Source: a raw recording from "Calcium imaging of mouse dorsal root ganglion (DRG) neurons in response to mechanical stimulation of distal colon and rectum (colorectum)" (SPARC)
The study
The authors image whole mouse dorsal root ganglia (DRG), ex vivo and still connected to the colorectum, while stimulating the colorectum mechanically (distension, mucosal shear) and then chemically, to characterise its sensory neurons and locate them across spinal levels.

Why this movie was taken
It is one of many recordings collected across mice, ganglia and stimuli, not selected for its content. It shows the T13 DRG of a male mouse, 8.8 weeks, saline group. VGLUT2 neurons express GCaMP6f (brighter when calcium rises); only a small share serve the colon. The stimulus, read from the file name, is fluid flow along the colorectal lining; onset times are not recorded. Top: widefield fluorescence, reduced in size. Bottom: the same field aligned, each spot's rise over baseline relative to its surroundings (black none, white 4%), lightly smoothed; it hides field-wide changes, and movement, focus shifts, debris or dust can light it up. 175 frames, 0 to 34.8 s, one kept in 20, so brief events can be missed. Scale is unknown; the record's pixel size and frame rate do not fit this file.

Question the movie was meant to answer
Do any neurons in this ganglion change calcium during mucosal shear, and if so where and when?

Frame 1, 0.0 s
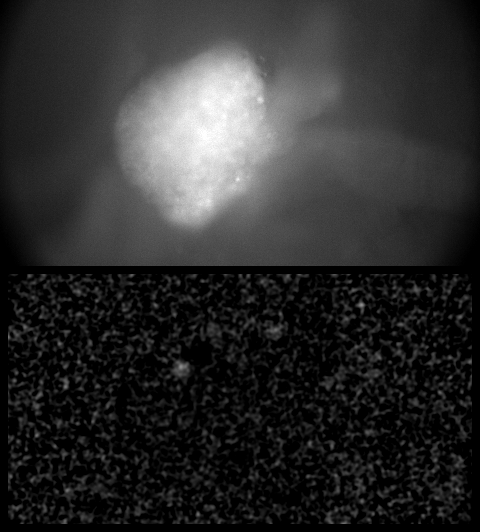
The T13 dorsal root ganglion packs sensory cell bodies into a bright mass, with paler nerve or root trunks leaving it out of focus. Each neuron sends one axon branch to the periphery and another to the spinal cord. At this level, colonic afferents are known to travel mainly through the splanchnic nerves, and they are a small minority among neurons serving skin, muscle and other viscera. Fluid shear should deform endings near the colorectal lining and open mechanosensitive channels. If the resulting spikes invade the soma, voltage-gated calcium channels open and GCaMP6f brightens within a fraction of a second, then fades more slowly as calcium is cleared. The experiment therefore asks which few somata follow the shear.

Most of the ganglion is now quiet relative to its surroundings. Its steady glow is resting GCaMP6f pooled from many overlapping neurons, so it does not indicate activity. One compact, probably soma-sized spot inside the ganglion, on the side away from the bright specks at its margin, stands modestly above baseline. It may be a neuron already firing spontaneously or recovering from earlier activity, but one frame cannot exclude a focus or baseline offset. Without a known stimulus onset, it cannot be attributed to shear.

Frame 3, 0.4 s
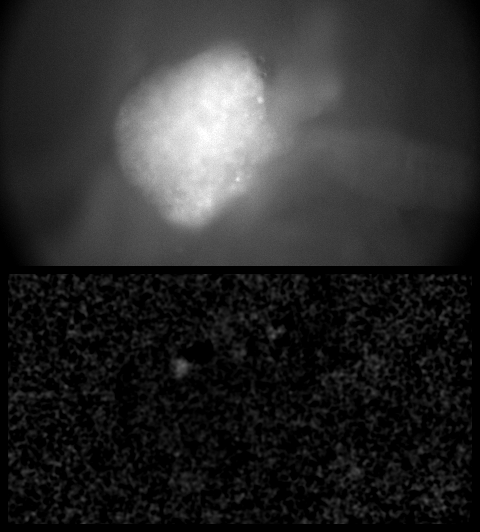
No neuron visibly starts a calcium response over this interval. The candidate soma stays modestly above baseline through 0.4 s without a clear rise or decay. If the signal is neuronal, calcium entry and clearance are either close to balance, as during ongoing firing, or its calcium is falling too slowly to see here; a soma can take seconds to clear calcium after a burst. It is not a fresh response whose onset could be matched to shear.

A patch just beside that soma sits below its surroundings throughout, so the pair may also reflect tissue displacement or a focus offset from baseline. Some marginal specks blur slightly in the raw view, so I would trust the faint, persistent signal near that edge even less. The rest of the ganglion shows no new localized activity, which is compatible with shear not yet having begun or with few responsive colonic afferents here.

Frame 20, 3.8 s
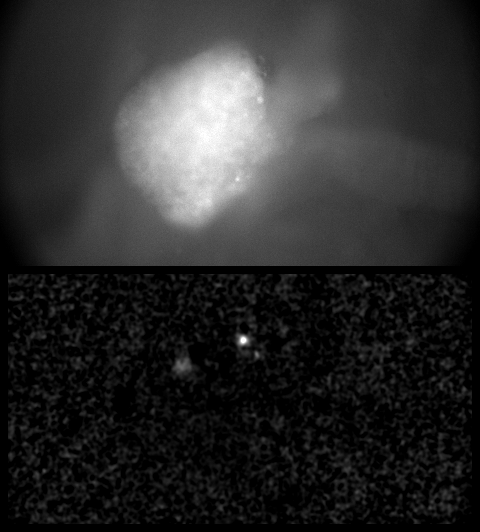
One neuron near the speckled margin of the ganglion has probably just fired, giving the first clear calcium onset of the recording. Its site is at background through 2.4 s, faintly visible by 2.6 to 2.8 s, near its maximum by 3.4 s and still bright at 3.8 s, about 5% above its immediate surroundings. A rise within about a second that then holds fits a burst of spikes invading the soma, opening voltage-gated calcium channels faster than pumps and buffers can clear the calcium. The spot is tighter than the earlier candidate, perhaps because this soma is smaller or nearer the focal plane.

A much fainter point near it, present since a little after 2 s, lies close to the marginal specks, so slight movement could explain that one. The ganglion hardly moves while the bright spot rises, which makes displacement a poor explanation there.

The earlier candidate barely changes over these seconds, which makes recovery from a burst less likely than steady firing or a baseline offset. A single responder could be a shear-sensitive colonic afferent or a spontaneously active neuron; without the stimulus time these cannot be separated.

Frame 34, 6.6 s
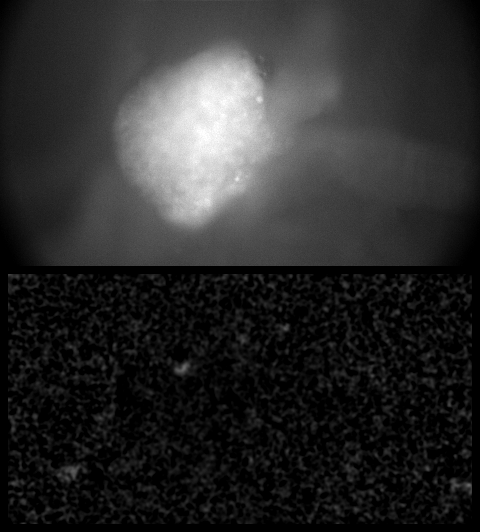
The neuron near the speckled margin has stopped firing, or nearly so, and is clearing its calcium. Its signal stays high through 4.2 s, is clearly weaker by 4.8 s, halves at about 5 s and is only a faint trace by 6.6 s. A rise within about a second followed by a fall over 2 to 3 s is the asymmetry expected when a short spike burst lets calcium in quickly and pumps, exchangers and mitochondria remove it more slowly. That shape, at a fixed site in a ganglion that hardly moves, makes a focus shift less likely. Sustained shear could produce such a brief response in a rapidly adapting afferent, and mucosal afferents are known to answer light stroking with a brief burst (PMC6288476), but so could a single spontaneous burst.

The earlier candidate is probably not a neuron. It holds level until about 5 s, then shrinks by 6.2 s as the dark patch beside it slides toward it. A bright and dark pair that moves over a still ganglion fits drifting material better than slow recovery of calcium. Two faint patches at 6.6 s lie outside the ganglion and are probably drifting material too. No second neuron clearly joins in.

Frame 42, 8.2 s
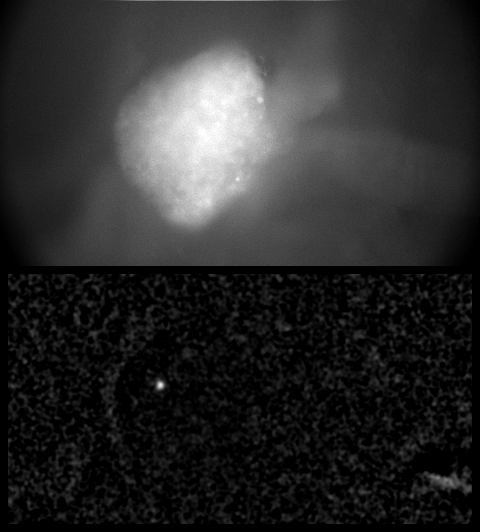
A second neuron is probably firing, this time toward the ganglion margin opposite the bright specks. Its site is at background through 6.8 s, faintly visible by 7.0 to 7.2 s and increasingly bright through 8.2 s. This climb over about a second suggests repeated spikes whose calcium entry adds up faster than the soma can clear it. The first neuron's signal has decayed to a faint remnant and does not rise again, so the two did not fire together; common drive by shear would then require different thresholds or adaptation, and independent spontaneous firing fits equally well.

The broader candidate nearby fades to background between 6.0 and 7.2 s, once the dark patch has slid into its place. Both members of the pair are now gone, so drifting material explains it better than calcium. The second neuron's site is separate from that pair, compact and still rising, and the ganglion itself moves only by a small fraction of a soma, so a calcium response is the better reading there. The streak outside the ganglion, paired with a dark patch, is probably more drifting material.

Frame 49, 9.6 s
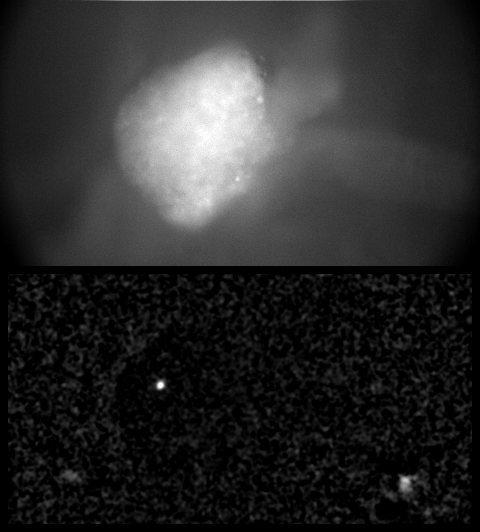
The second neuron is probably still firing. Its soma stays bright throughout and is somewhat brighter at 9.6 s than at 8.2 s, so calcium entry has at least matched clearance for more than 2 s since the signal appeared near 7.2 s. The first neuron was already fading about 1 s after it became bright, so this looks like a longer spike train rather than one brief burst. Near the top of the display's range, the signal cannot show whether calcium has reached a plateau.

The dark rim along the nearby ganglion edge weakens by 9.6 s while the soma stays bright. That makes tissue displacement a poorer explanation and strengthens the calcium reading.

If shear is driving this cell, it behaves more like a slowly adapting afferent than the first; sustained spontaneous firing would look the same. No other neuron clearly joins. The patches outside the ganglion change shape and place within fractions of a second, as moving tissue or debris would.

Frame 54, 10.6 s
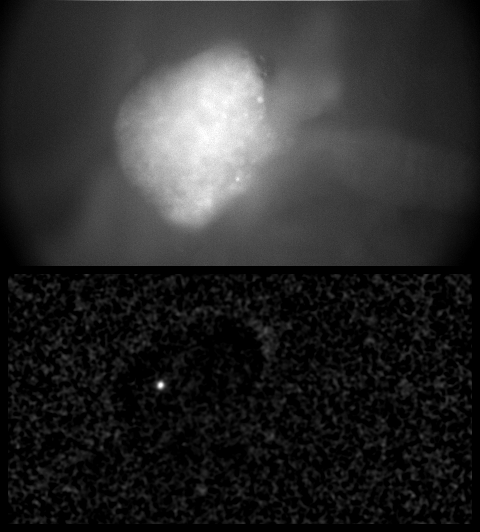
The second neuron keeps its calcium high, now more than 3 s after its signal appeared. Its soma stays bright and compact at the same site from 9.6 to 10.6 s, slipping only slightly from its peak near 9.6 s. If it had stopped firing and cleared calcium at the first neuron's pace, it should have faded visibly by now, so continued spiking is the likelier explanation, although clearance may simply be slower in this cell.

At 10.6 s the ganglion darkens just inside part of its speckled margin while a faint, broad rim brightens outside it. The tissue edge itself stays where it was, so this is more likely material drifting through the light path and scattering the resting GCaMP6f glow than displacement or new neurons firing. The second soma keeps its signal as this begins. The two patches outside the ganglion fade away, as expected of drifting material. No other neuron clearly joins, so any shear drive at this moment is reaching very few visible cells.

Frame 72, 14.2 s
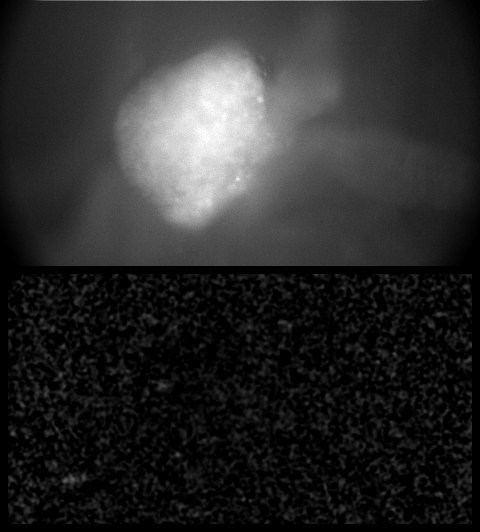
The second neuron has probably stopped firing, or slowed to a few spikes, and is clearing its calcium. Its soma is still bright at 11.0 s, drops to less than half by 11.8 s, recovers slightly to a lower level that lasts from 12.2 to about 13.2 s, and is only a faint, blurred trace by 14.2 s. The pause in the decline suggests a tapering spike train whose last spikes briefly offset pumping, rather than simple clearance after an abrupt stop. A shadow crosses the speckled margin toward this soma from 10.8 to 11.2 s and may dim it at the end, but the shadow is gone by 11.4 s and the signal keeps falling, so most of the drop is probably real. The ganglion does not shift as it passes, which points to material drifting overhead.

The response lasted roughly 6 to 7 s, against about 2 to 3 s for the first neuron. The decline could mean that shear ended, that the afferent adapted, or that a spontaneous train ran out.

A small, faint point near the tapered end of the ganglion appears by about 11.4 to 11.8 s, about 1% above its surroundings, and lingers weakly. It holds one place in tissue that is nearly still, so a weakly active third neuron is plausible.

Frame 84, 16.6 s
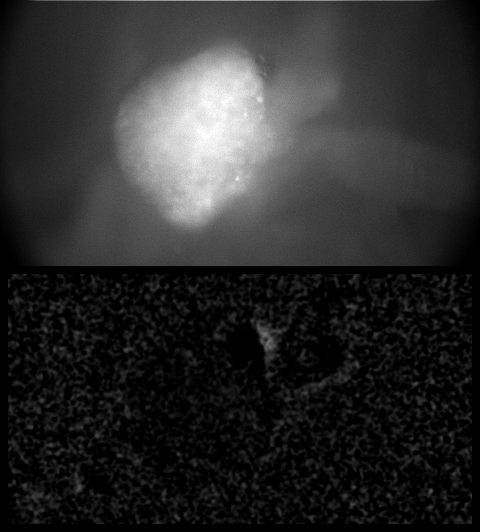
The second neuron has finished clearing its calcium: its faint trace at 14.2 s is lost in the background by about 15.6 s and does not return, so its spike train is over or too sparse to detect.

The weak third candidate, near the tapered end of the ganglion, flares again at 14.6 to 15.2 s, reaching about 2% above its surroundings, then falls by 15.4 s to a faint trace at 15.8 s. It does so at the same fixed site while the ganglion is almost still, so a brief spike burst is the more plausible reading, although the point is very small. Another point, at 14.8 to 15.6 s, lies by the speckled margin and is less secure.

From 16.2 s a dark patch with a bright edge plays over the speckled margin and the adjoining nerve or root, changing place within fractions of a second. The ganglion outline and its cells stay put, so this resembles the shadow near 11 s: probably material carried past in the bath, not traction. No neuron clearly fires with it.

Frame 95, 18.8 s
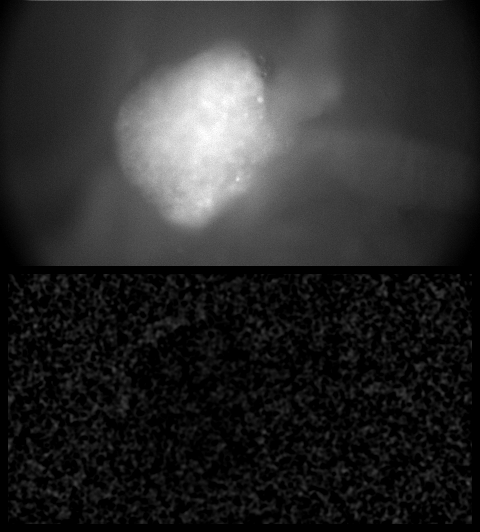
No neuron visibly fires in this interval, and the view of the ganglion clears. The shadow continues to 17.0 s, when it darkens another part of the ganglion on the speckled side, but the whole pattern is gone by 17.4 s. GCaMP6f signals in the two responding somata took a second or more to fade, so a dark patch that moves across many cells and vanishes this abruptly fits material drifting through the light path, not a calcium change.

From 17.4 to 18.8 s, both earlier responders stay at background and the weak third candidate is at or close to it. Their calcium has evidently returned close to baseline, and any remaining spikes are too few to register. The cells stayed in place while the shadow passed, so it is no evidence that the nerve or ganglion was tugged. A faint patch outside the ganglion at 17.6 s is gone by 18.0 s, probably more drifting material. This silence could mean that shear is off, that the afferents have adapted, or that spontaneous firing has paused.

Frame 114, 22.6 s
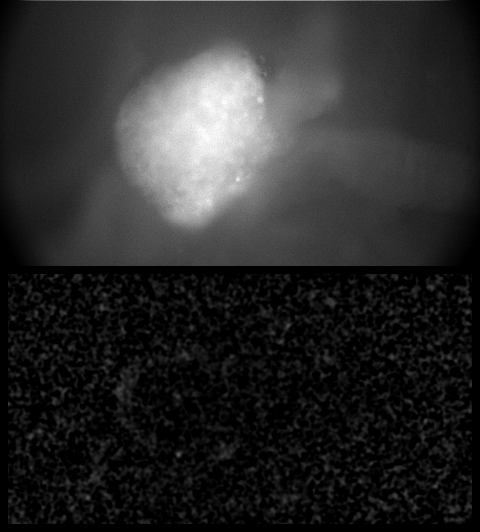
The weak third candidate becomes active again after the silence: the small soma near the tapered end, which flared near 15 s, is probably firing a few more spikes. Its site is near background through 20.0 s, shows a faint point by 20.4 to 20.8 s, stays weak at 21.4 s, peaks modestly at 22.0 s and is fading at 22.6 s. Returning at exactly the same place, in tissue that hardly moves, favours GCaMP6f reporting calcium over drifting debris. The uneven climb would fit sparse spikes adding small amounts of calcium. The point is smaller and much fainter than the first two responders, so it may be a deeper or small soma. Irregular repeated bursts look more like spontaneous firing than an answer to one period of flow, though an intermittent stimulus cannot be excluded.

The ganglion rim opposite the specks keeps a faint, broad arc, perhaps slow drift or focus change, which calls for some caution. Other faint spots last only single frames, apart from a weak patch beginning at the speckled margin near 22 s. The first two responders stay quiet, so nothing here suggests renewed common drive of those cells by shear.

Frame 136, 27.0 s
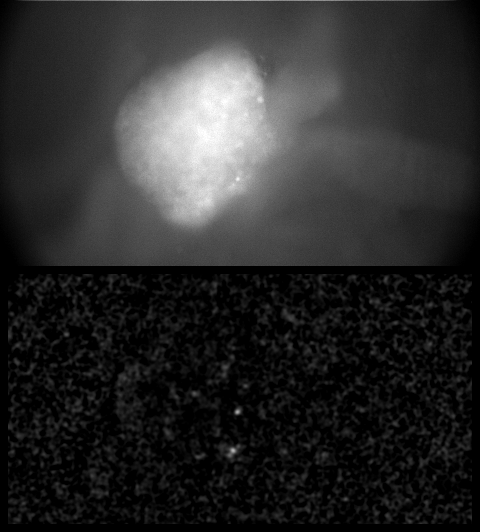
Two sites on the speckled side of the ganglion become active almost together and stay so, the closest thing yet to a shared response. One, in the ganglion interior, is near background at 23.4 s, compact and bright by 24.0 s, and steady to 27.0 s. That could reflect a spike burst followed by continued firing that keeps calcium entry matched to clearance. The other, at the speckled margin, builds from a faint patch at 22.6 s through 24.8 s and remains bright. They are not quite alone: a weaker interior point and another near the speckled margin begin within about a second of them, and others are emerging by 25 to 27 s.

Such a staggered, sustained group could mean that shear recruited several slowly adapting afferents, but shared movement or focus drift could also link them. The marginal site is irregular and lies beside a bright speck, and the opposite rim's arc persists. Against that, the ganglion moves very little, and its rim brightened before these sites and then held level. The compact interior spot is the best single neuronal candidate.

The tapered-end candidate flickers back only around 24.0 s, so it is not part of the sustained group.

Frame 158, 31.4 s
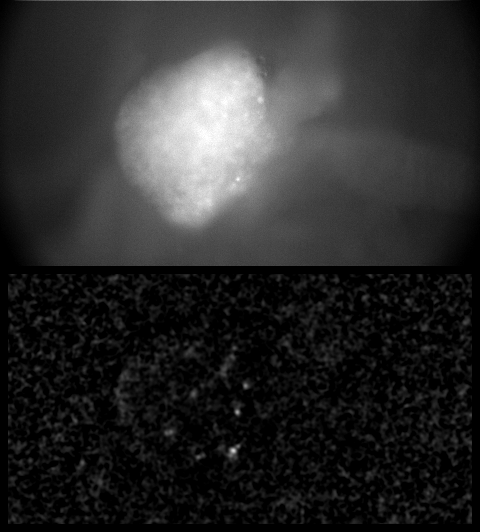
Several sites in the ganglion now hold weak, sustained rises, which may be tonic firing in a small group of somata. The compact interior site and the marginal one stay up throughout. One near the speckled margin stands out by 27.8 s and persists, while two in the interior and one near the tapered end build slowly to a plateau near 30 s, without the rapid rise and decay of the first responder. Ramping spike trains could add calcium this way, and so, in principle, could slow focus drift or movement caused by the flow.

Drift is not the obvious answer, however. The spots brighten by about 1 to 3% at fixed places with few comparable dark ones, whereas a focus change should dim some cells as it sharpens others, and the ganglion barely shifts. The opposite rim's arc was there before the group and does not climb with it. In another shear recording of this ganglion, at a different focus, the same places brighten in nearly the same order from about 21 s; they do not in two distension recordings. That makes a link to the shear run plausible, whether through calcium or through repeatable movement.

The compact interior site stays up to 31.4 s, more than 7 s after its onset, with no clear decline.

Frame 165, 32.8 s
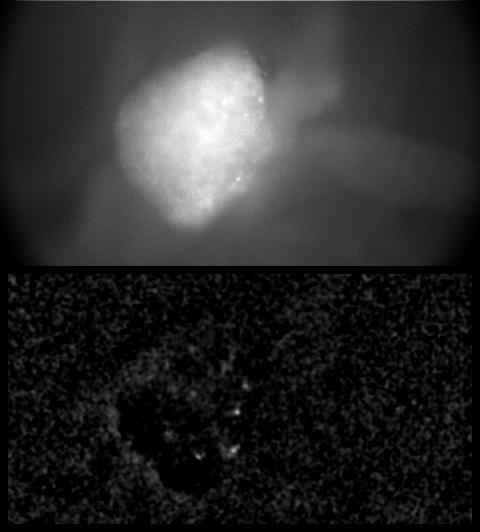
A broad shadow crosses the ganglion, and no neuron clearly starts a calcium response. At 32.2 s it covers the lower speckled side, by 32.4 s the tapered end, and by 32.8 s it has moved on to the flank opposite the specks, with a faint halo just outside. Resting calcium in so many somata would not drop together within about 0.4 s, and a calcium change would not travel across the ganglion and brighten the space beyond its edge. The ganglion's outline stays in place, so drifting material is probably scattering its resting GCaMP6f glow; tilt or displacement is not needed to explain it.

The compact interior site and the marginal site both dim at 32.2 to 32.4 s as the shadow passes over or beside them, and both largely recover by 32.8 s. Their dip therefore says nothing about spiking. The interior site, now about 9 s after onset, is as strong as before, which fits continued firing without proving it. The small paired point at the tapered end also dims and returns with the shadow, so its changes of shape are not evidence of activity. Nothing here indicates shear recruiting new afferents.

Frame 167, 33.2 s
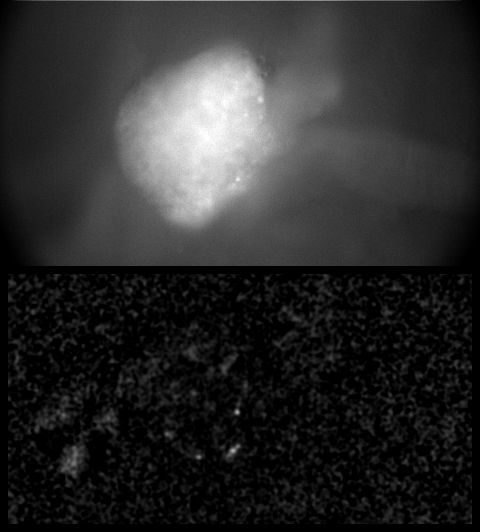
The shadow leaves the ganglion across the flank opposite the specks, and again no neuron clearly starts to fire. The darkened area is already shrinking by 33.0 s and nearly gone at 33.2 s. It keeps moving in one direction as it goes, and the ganglion's outline does not jump back, so drifting material moving off the tissue explains the recovery better than recoil, refocusing or a shared calcium change.

The compact interior site stays bright and keeps its full strength, more than 9 s after onset, so continued firing remains possible. The marginal site and the tapered-end point are also still present. One small point near the speckled margin weakens between 32.8 and 33.2 s, although the shadow is by then on the far side; that could be a lull in a weakly active soma, but the signal is close to the noise.

New broad patches outside the flank, near a pale trunk, appear at 33.0 s as the shadow reaches that side, and change shape by 33.2 s. They are probably the same drifting material, bright against the dark surround, rather than axonal calcium. Nothing here points to shear.

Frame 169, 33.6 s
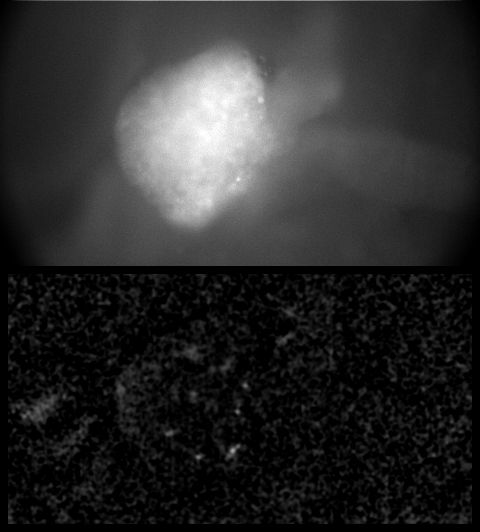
The shadow has cleared the ganglion, and no neuron clearly starts a calcium response. The broad brightening along the flank opposite the specks, hidden while the shadow lay there, returns by 33.4 s and strengthens at 33.6 s. It covers many somata and the tissue edge together, which fits a slow optical change or drift better than calcium in individual cells.

The compact interior site, steady through 33.4 s or nearly so, falls to about half by 33.6 s, roughly 9.6 s after its onset. Its neighbours do not fall with it: the marginal site, the tapered-end point and the interior points are nearly unchanged, and the nearby bright speck stays equally sharp. Defocus is therefore a poor explanation. A neuron pausing its spike train would dim alone like this, but the first neuron took about a second to lose half its signal, so noise or brief local shading may exaggerate the step.

The small point near the speckled margin regains part of its signal at 33.6 s. The patches outside the flank stretch and shift within 0.4 s, as drifting material would. Nothing ties these changes to shear.

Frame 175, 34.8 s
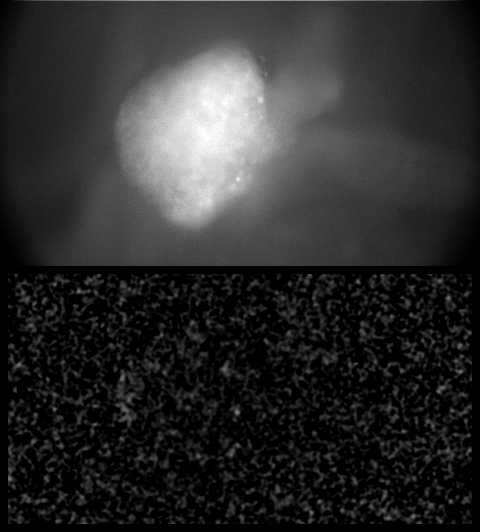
No neuron clearly starts to fire as the recording ends; instead most of the weak, sustained group fades. The marginal site falls to about half between 33.6 and 34.4 s, and the small tapered-end and interior points weaken with it. Ganglion texture and the nearby bright speck stay equally sharp, and the rim's arc outlasts the group, so simple refocusing is not well supported. Somata ceasing to fire together, as at the end of a stimulus, would look like this, but without its timing the link to shear is a guess. The patches outside drift away.

The compact interior site behaves differently. It is at its weakest at 33.8 s, recovers by 34.2 s and is still present at 34.8 s despite a noisier final frame. Its dip at 33.6 s was not the end of its signal, and nearly 11 s after onset continued firing remains possible.

Overall, the first two responders remain the best evidence of neuronal activity: about 2.6 to 7 s and 7 to 15 s. A small tapered-end soma probably fired weakly and repeatedly, and the late group is a candidate sustained response. Without shear times, none can be called a colonic afferent.

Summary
The T13 ganglion holds the cell bodies of sensory neurons, a few of which serve the colon. Shear at the lining should open mechanosensitive channels in their endings; spikes reaching the soma admit calcium, and GCaMP6f brightens until pumps and exchangers clear it.

Most visible neurons stayed quiet. One near the speckled margin probably fired a short burst, appearing at about 2.6 s, full by 3.4 s and mostly cleared by 6.6 s. A second, toward the opposite margin, climbed from about 7.0 s, stayed bright to 11 s and cleared in steps by about 15.6 s, as a longer spike train would. A small soma near the tapered end probably fired weakly and repeatedly at one site, at about 11.4 to 13 s, near 15 s and at 20.4 to 22.6 s. The broad spot of the first 6 s was probably drifting material.

From about 22.5 to 26 s several sites brightened by 1 to 3% and stayed up; most faded at 33.6 to 34.6 s, but a compact interior one, from about 23.8 s, persisted. Shadows near 11, 16.2 to 17 and 32.2 to 33.2 s crossed a ganglion that hardly moved, so they were probably drifting material, not displacement.

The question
Partly. Two neurons probably changed calcium: one near the speckled margin at about 2.6 to 7 s (frames at 3.8 and 6.6 s), and one toward the opposite margin at about 7 to 15 s (bright at 8.2 s, absent at 16.6 s). The small tapered-end soma is a weaker third (14.8 and 22.0 s). The late group, on the speckled side, in the interior and near the tapered end, is a candidate (27.0 and 31.4 s).

Whether shear drove any of them is not answered, because stimulus times are missing. The late group is the best lead: in another shear recording of this ganglion the same places brightened in nearly the same order and faded near 33 to 34 s, and they did not in two distension recordings. Repeatable flow-induced movement could still do this. Sampling one frame in 20 could miss brief responses, and the display hides ganglion-wide changes.

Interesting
1. The two main responders differed: about 2 to 3 s against 6 to 7 s near their peaks, with little overlap. They could be rapidly and slowly adapting afferents, or independent spontaneous cells. The first site also fired once, similarly, in a distension recording at the same focus, where the tapered-end site burst repeatedly. Muscular-mucosal afferents answer both stimuli (PMC6513768), but spontaneous firing would also recur. I am fairly confident of the difference, not its cause. Repeated, timed shear with full-rate imaging, plus colonic retrograde tracing, would test this.

2. The late group rose over seconds in sequence, almost purely as brightening, without measurable blur or shift. It could be weak tonic firing or a movement out of the focal plane that flow repeats. Confidence is moderate that it recurs, low that it is calcium. Volumetric imaging with a calcium-insensitive reference, or blocking spikes with tetrodotoxin plus a Nav1.8 blocker, would separate these.

3. Shadows swept across the ganglion, dark over the tissue and bright beyond it, without clearly recruiting neurons. I am confident that the last one travelled while the ganglion stayed put. The material might be carried by bath flow and might even mark the stimulus. Synchronised flow records and flow-off controls would tell.

